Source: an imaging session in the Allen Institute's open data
# The task got harder, and a few neurons fired for longer

For nine minutes, one neuron in the motor cortex of a thirsty mouse controlled a water port. Eighteen trials in, the port was made about four times less responsive to it. The wait for water lengthened, and the neuron and a few of its neighbours at once kept firing for longer. One of them, about ten cell bodies away and with no direct hold on the port, went on doing so for the rest of the session. The controlling neuron made no lasting gain, and by the end the trials took twice as long as at the start.

Both cells belonged to a small group that burst together at the start of each trial. Some members gave nearly the same response every time, whereas others followed the circumstances of the moment. Three of them were already firing together before the task began, in alternation with a cell that seemed to prefer stillness. The session shows what a patch of superficial motor cortex brings to a task before any clear learning takes hold.

## The circuit and the experiment

Layer 2/3 of motor cortex combines input from sensory cortex, thalamus and other frontal areas, and passes the result to the deeper neurons that influence movement. A brain-computer interface gives one of its cells a known consequence. The fluorescence of this "conditioned neuron", which rises when it fires, sets the speed at which a water port approaches the mouth.

In the published version of the task (Daie and colleagues, 2026, bioRxiv preprint), the port withdraws, a tone sounds, and the mouse has ten seconds to bring the port back. After a reward, the neuron must fall quiet before another trial can begin. Mice in that study improved within tens of trials, and the conditioned neuron increased its activity more than most of its neighbours.

Here, a head-fixed male mouse, nearly five months old, sat in a tube while a field 120 µm deep in primary motor cortex was imaged 58 times a second. This account covers 68 seconds of spontaneous activity and, after a brief false start, 55 complete trials. The threshold for moving the port stayed fixed throughout. At about trial 19, the signal above threshold needed for full speed was raised 4.1-fold. I call the trials before this easy and those after it hard.

The mouse carried the gene-editing enzyme Cas9, and the experimenter described the field as a "knockout site". The targeted gene is not recorded, nor is the meaning of a red label carried by some neurons, nor the animal's earlier training. None of the five cells at the centre of this account was detectably red. Nothing below can be attributed to a knockout.

Trial starts are known, but licks, rewards and port positions were not available, so the port's travel is inferred from the published rules and the timing of trials. Small displacements of the brain stand in for body movement. On hard trials they formed a bout that peaked about 4.8 seconds before the next trial, probably when the mouse collected water. Activity is given as ΔF/F, where 1 means a rise equal to the cell's resting brightness.

## Four cells carry most of the trial-start signal

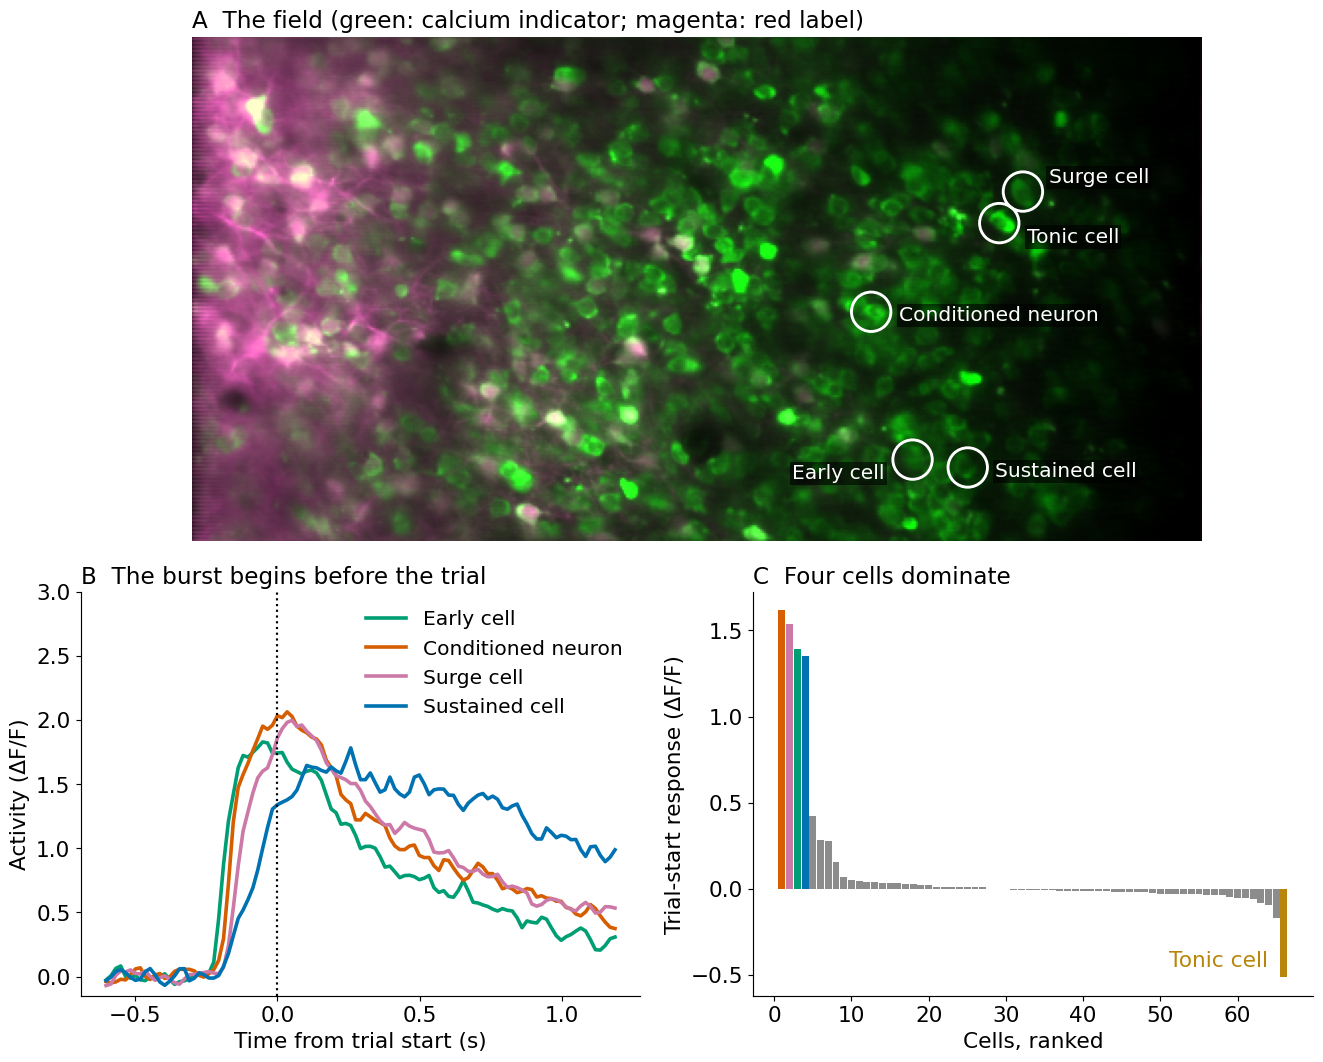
A few hundred cell bodies were visible, but only 66 sources, which I call cells, were active enough to be picked out. Even these were mostly quiet. The median cell produced 2.4 calcium events a minute, typically 1.2 ΔF/F high and a third of a second wide at half height in lightly smoothed traces. The ten red cells had no clearly different rate (3.7 a minute against 2.3). Their events were about a quarter smaller, which a difference in brightness could explain.

Seven of the 66 cells were excited at trial start more than chance timing would allow, and two or three were suppressed. Four of the excited cells supplied 78% of the summed increase. Each peaked near 2 ΔF/F and gave a clear event on at least 51 of the 54 starts that could be measured. The surrounding mesh of axons and dendrites brightened by only about 7%, far too little to account for them. One of the four was the conditioned neuron. I name the others for their habits: the early cell, the surge cell and the sustained cell. The same four led the field in both the first and the last third of the session.

Their bursts began before the trial did. The early cell reached half its peak about 170 ms before the start, the conditioned neuron 155 ms before, the surge cell 120 ms before and the sustained cell 50 ms before. The first two differ by only one imaging frame, but the sustained cell clearly rose last.

This lead need not mean anticipation. The rise was abrupt, with no preceding ramp, and in the published task the port takes about 300 ms to withdraw before the trial opens. The likeliest trigger is therefore that withdrawal, heard or felt through the whiskers, or a quick movement in reaction to it. A similar concentration is known in superficial whisker cortex, where about 1% of excitatory neurons carry nearly half the response to touch (Voelcker, Pancholi and Peron, 2022, Nature Communications). A few motor cortex cells may likewise receive enough input to fire every time while their neighbours stay below threshold.

## The conditioned neuron set the pace in two opposite ways

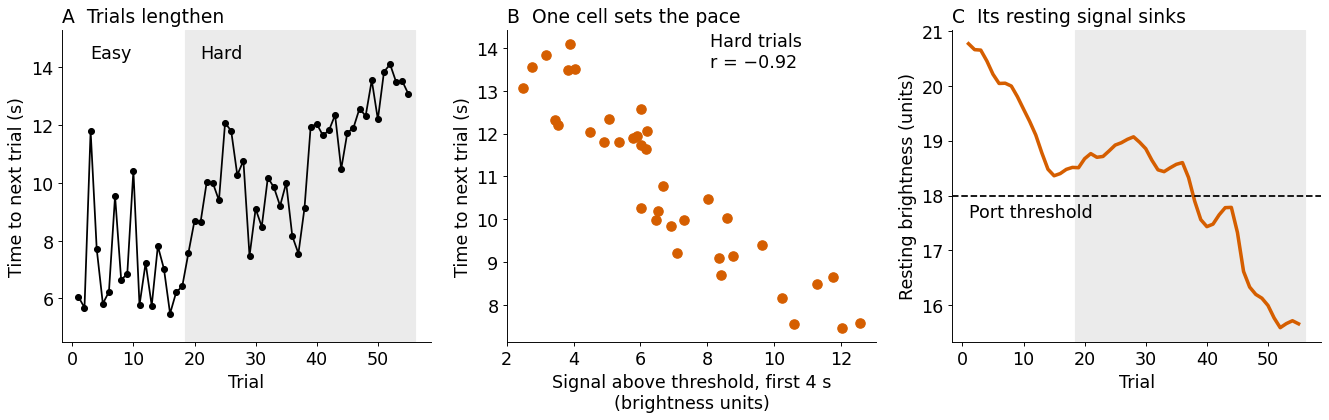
The records do not name the conditioned neuron, but its influence identifies it. On hard trials, the more signal one cell produced above threshold in the first four seconds, the sooner the next trial came (correlation −0.92). With the session's slow trend removed, the correlation was still −0.84, against −0.56 for the next best of the 38 sites monitored live. The same cell came first in odd and even trials taken separately.

On the 18 easy trials it also seemed to cause delay. Its opening burst was probably enough to bring the port in almost at once, and the median trial cycle took only 6.5 seconds. But when the cell was still active 2.5 to 4 seconds after the start, the cycle lasted longer (rank correlation +0.69, again the strongest of the 38). This fits the rule that the neuron must fall quiet before a new trial begins.

So the change in difficulty also changed what paid. At first, the mouse was best served by a brief burst followed by silence. Afterwards, it needed prolonged firing. The starting point was also unusual. The published experiments chose neurons with weak trial-start responses, so that success required something new. This neuron had the largest such response in the field, and the easy trials probably demanded no learning at all.

## When the port slowed, firing stretched to fill the wait

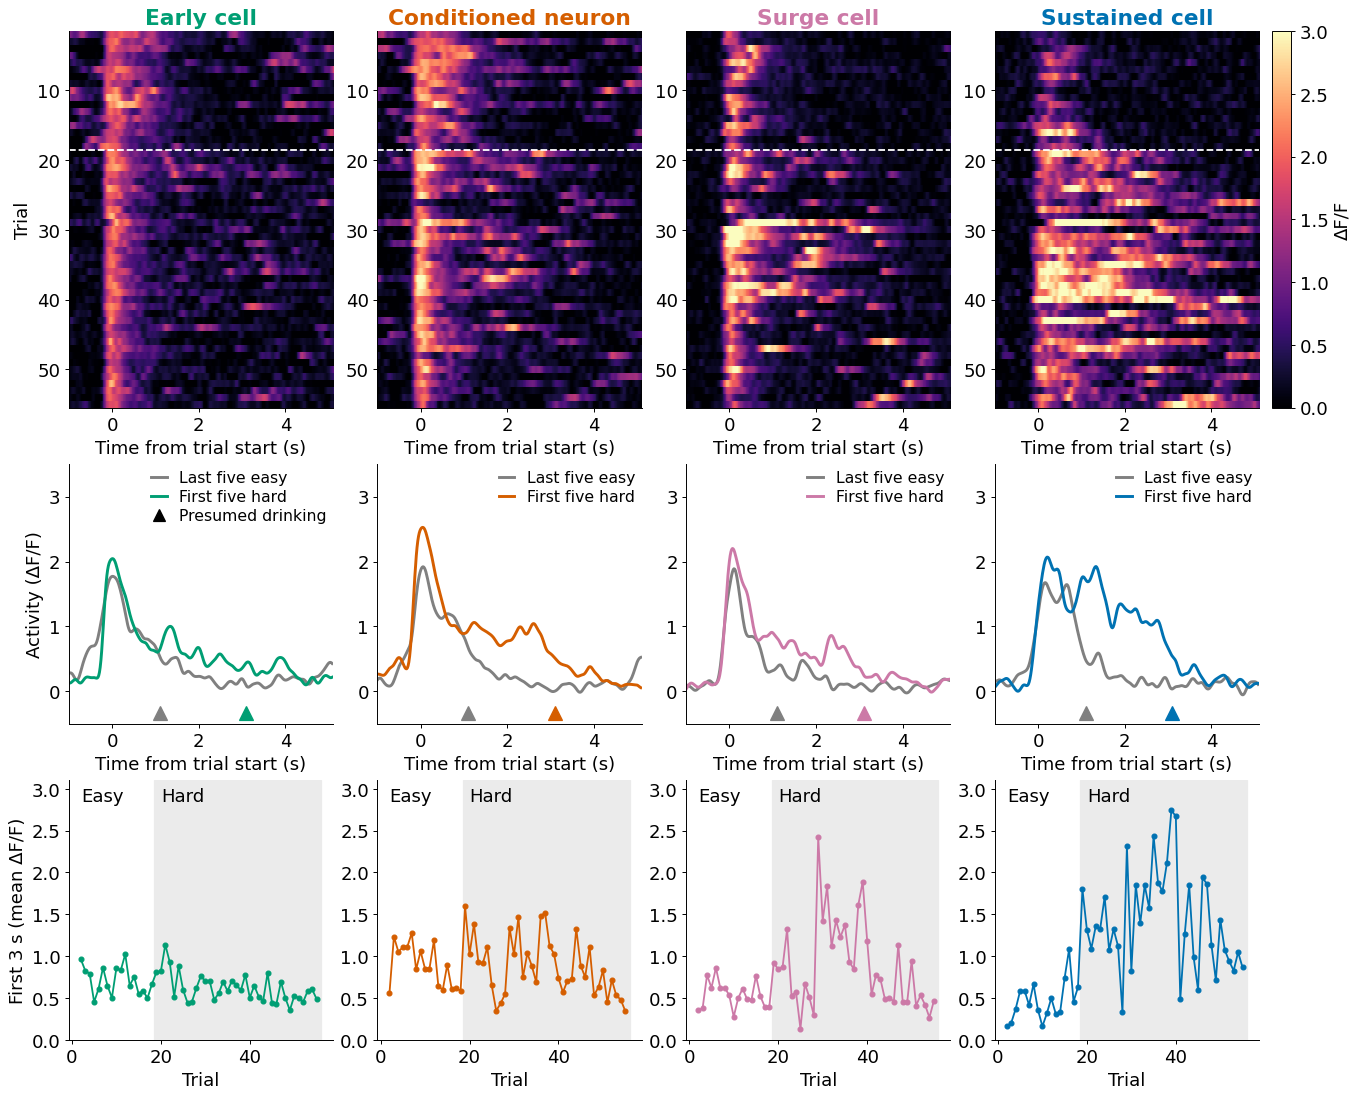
The presumed drinking bout came about one second after the start on easy trials, three seconds after it on the first five hard trials, and five seconds after it on hard trials as a whole. The sustained cell followed suit. Its activity typically ended 0.9 seconds into an easy trial and four seconds into a hard one, and among hard trials it ended later on the longer ones (rank correlation 0.65). Its mean over the first three seconds tripled, from 0.44 to 1.40 ΔF/F, and 26 of the 37 hard trials exceeded its best easy trial. The next largest change in the field, in the surge cell, was about a third as big.

At the switch, the cell fired for longer rather than harder. Averaged from trial start to the drinking bout, its activity was 1.33 on the last five easy trials and 1.24 on the first five hard ones. Its opening burst did grow over the session, from 0.97 on easy trials to 1.64 on hard ones, but about half of that growth preceded the change in difficulty.

The conditioned neuron also responded at first. Across the five trials on either side of the change, all after a small jump in focus during trial 13, its three-second mean rose from 0.65 to 1.17. That was second only to the sustained cell (0.62 to 1.35), and the surge cell rose too (0.51 to 0.90). The difference lay in persistence. The conditioned neuron averaged 0.99 over the first twenty hard trials and then fell to 0.71. Because it had also been strong early in the session, its overall means were alike, 0.87 on easy trials and 0.86 on hard ones, although the focus jump and later dimming blur that comparison. The early cell changed little overall, from 0.69 to 0.60.

The speed of the change argues against gradual learning. It was fully present on the first hard trial. The simplest reading is that these cells, the sustained cell above all, are active while the port is on its way and stop when the mouse drinks. Three seconds of an easy trial held mostly drinking and its aftermath, whereas three seconds of a hard trial held mostly waiting. The sustained cell might follow whisker contact, a held posture, or the expectation of water. Its longer firing is thus probably a consequence of the slower port, and need not reflect any change in the circuit.

## The surge cell doubled its response for eleven trials

A second change came with no alteration in the task. Just before trial 29, the mouse made one of its largest movements between trials, and the field then produced one of its two biggest collective events. The surge cell reached 4.4 ΔF/F and stayed above half that level for 1.7 seconds.

Over the previous ten trials it had averaged 0.65. Over the next eleven, a little under two minutes, it averaged 1.32. Then it dropped back to 0.55. The run was too orderly for chance variation between independent trials, though its timing does not prove that the event caused it. The cell's resting brightness hardly changed across the step, which argues against a shift in focus.

A large event followed by a stronger response recalls the rapid plasticity of hippocampal neurons, in which one prolonged depolarisation can strengthen recently active inputs. The evidence here leans another way. The enhancement faded, and the cell had produced an equally tall event before the task. An equally large collective event in trial 46 left no lasting rise. The sustained cell also rose and fell over the same trials (1.22, then 1.88, then 1.11). My guess is a shared change of state, such as heightened arousal or a new posture that altered how the whiskers met the apparatus.

The conditioned neuron changed less over those blocks, from 0.88 to 1.04, but it did come out of a slump. It averaged 0.50 on the four trials before the event and 1.13 on the ten that began with it, and the median cycle shortened from 11.3 to 9.1 seconds.

## Three of the four fired together before the task

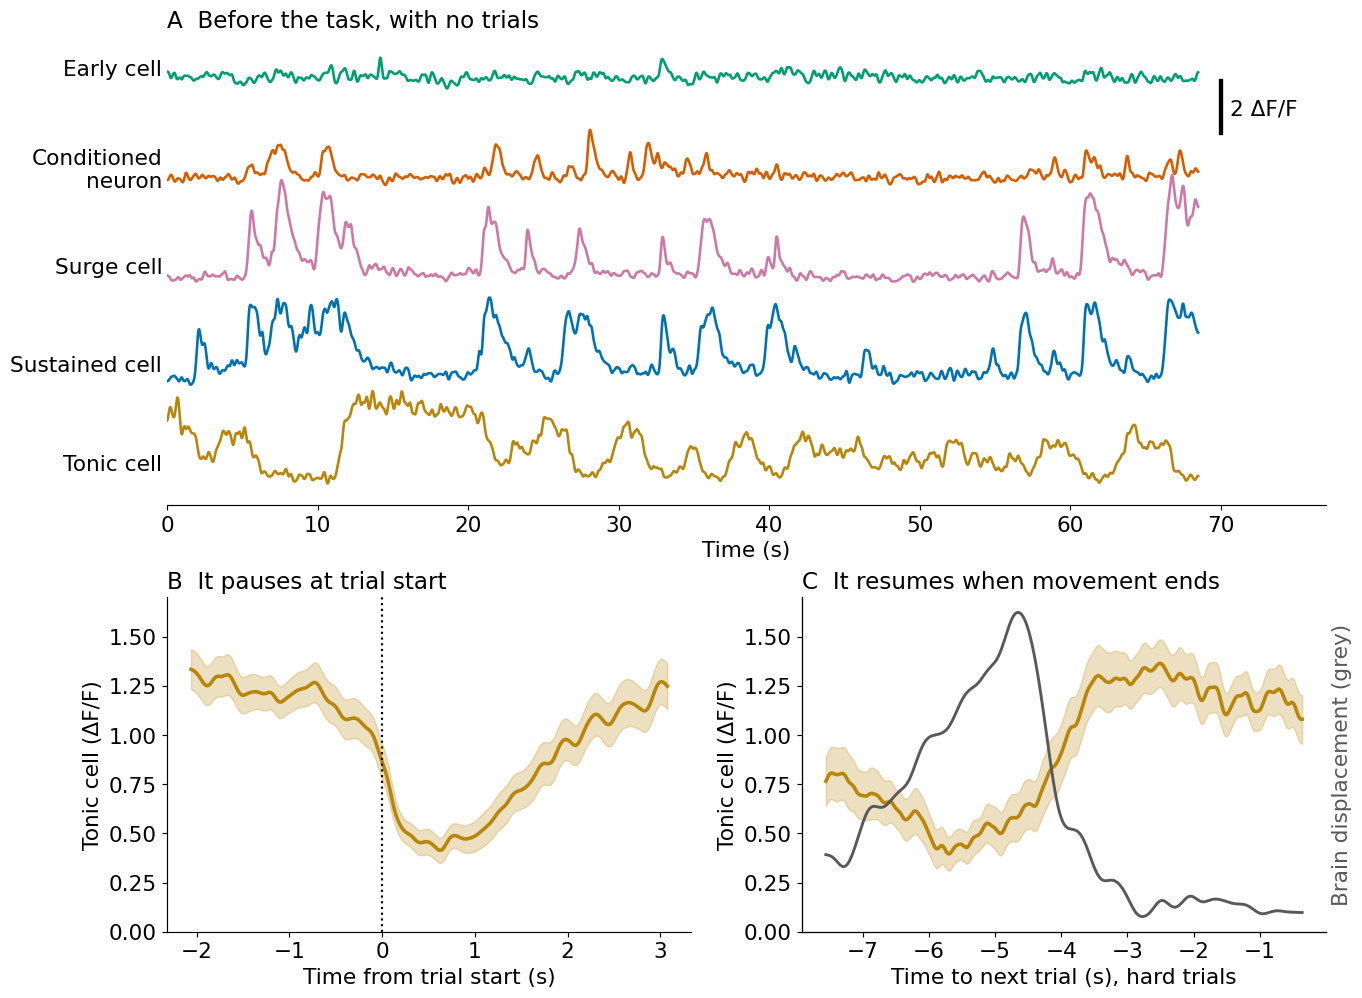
With no trials running, the surge and sustained cells already burst together, with a correlation of 0.84, the highest in the field. They lie about fifteen cell bodies apart, too far for light from one to contaminate the other. The conditioned neuron often joined them, correlating at just over 0.5 with each. The average pair in the field correlated at 0.03. Removing the fluctuations common to the whole field only reduced the mean correlation among the four from 0.41 to 0.34.

These bursts were not private to the group. Three other cells, all linked to movement during the task, followed the pair more closely than the conditioned neuron did (0.66 to 0.74). Discounting the activity of movement-linked cells left the pair's correlation near 0.7 and the conditioned neuron's near 0.3. Some of the spontaneous coupling therefore probably reflects bouts of movement or arousal.

The early cell was the exception among the four. It was nearly silent without trials and only weakly tied to the others (about 0.2). Yet during the task it was the most dependable of all. Its opening burst varied from trial to trial by just 14% of its mean, compared with 23% for the conditioned neuron, 40% for the surge cell and 44% for the sustained cell. The two cells that rose first were the steadier pair.

Two inputs would explain this pattern. One is fast, stereotyped and tied to the port's withdrawal, and it dominates the early cell's burst. The other is slower and tied to what the mouse is doing, and it dominates the surge and sustained cells. The conditioned neuron appears to receive both. Across hard trials, the responses of the early and sustained cells were almost unrelated (0.12), while the conditioned neuron varied with each (0.56 and 0.42). This is a hypothesis drawn from four cells, and correlations cannot separate shared input from direct connections. It would, though, explain why the conditioned neuron showed a weaker version of its neighbours' changes.

## A tonic cell pauses when the others burst

Two cell bodies from the surge cell lay a neuron with the opposite habits. It was active for 53% of the task, in plateaus lasting a median of 2.9 seconds. Its activity fell at 51 of 54 trial starts, on average from 1.20 to 0.47 ΔF/F. On hard trials it partly recovered during the wait, dipped again during the presumed drinking bout, and resumed as the movement ended. It was active in 68% of the stillest third of the session and 36% of the most restless third.

Before the task it already alternated with the bursting cells (correlation −0.47, stronger than at any of the control time shifts). The opposition therefore does not depend on trial timing. It is also unlikely to be the cell slipping out of focus. Its brightness swung about threefold even while the brain was still, whereas the real jump in focus changed it by only about 12%.

Few cells resembled it. Eight cells increased their activity with movement at correlations above 0.2, and only this one decreased so strongly. None of those eight belonged to the bursting four, so during the task general movement and trial onset were carried mostly by different cells. Some of the eight were sensitive to focus, which may inflate their link to movement.

In whisker cortex, superficial inhibitory neurons that express somatostatin hyperpolarise when whisking begins, while the other main classes depolarise (Kiritani and colleagues, 2023, PLoS One). The tonic cell behaves like such a neuron. If it is one, its pauses could release nearby dendrites from inhibition and permit the long bursts of the surge and sustained cells. No marker confirms its identity, and both sides could simply be following the same change in behaviour.

## Much of the late decline came from a dimming cell

Performance held up for twenty hard trials and then worsened from trial 39. The median cycle took 10.0 seconds in the first ten hard trials, 9.1 in the next ten and 13.3 in the last ten. It would be natural to conclude that the mouse was giving up, but the interface reads brightness, and brightness depends on more than firing.

The conditioned neuron's resting signal began the hard trials just above the port's threshold, at 18.8 units against 18. By the last ten it had sunk to 16.0 (second figure, right). At first, then, even resting fluctuations could readily nudge the port forward. Later, each burst had to make up a deficit before it counted. The median cell in the field also dimmed, by 12%, which points to bleaching or a slow drift in focus, although a loss of steady background firing may contribute.

Between the first and last ten hard trials, the neuron's signal above threshold fell by 53%. With its resting brightness rescaled to a constant level, the fall would have been 20%. By this estimate, dimming accounts for about three fifths of the lost drive, and other ways of judging the resting level give half to nearly all of it. The cell may also have fired less: its activity relative to its own baseline went from 0.88 to 0.62, though that is within its trial-to-trial scatter. The mouse therefore faced a task that kept getting harder after the experimenter had stopped changing it.

## What this session shows

In this one mouse, a few layer 2/3 neurons carried a fast, reliable signal at the start of each trial. Their membership in that group was stable, while some responses doubled in size or lasted several times longer, and stayed changed for minutes. The largest changes fell on two cells that already fired together spontaneously. The cell that earned the water shared in them, but less strongly and less lastingly.

That differs from the selective strengthening reported in other mice, but it does not demonstrate a learning defect. The hard task lasted under seven minutes, the control signal was fading, and there was no comparison site. The session suggests that a slower port can draw out a pattern the circuit already has, so that activity rises at once without anything new having been learned.

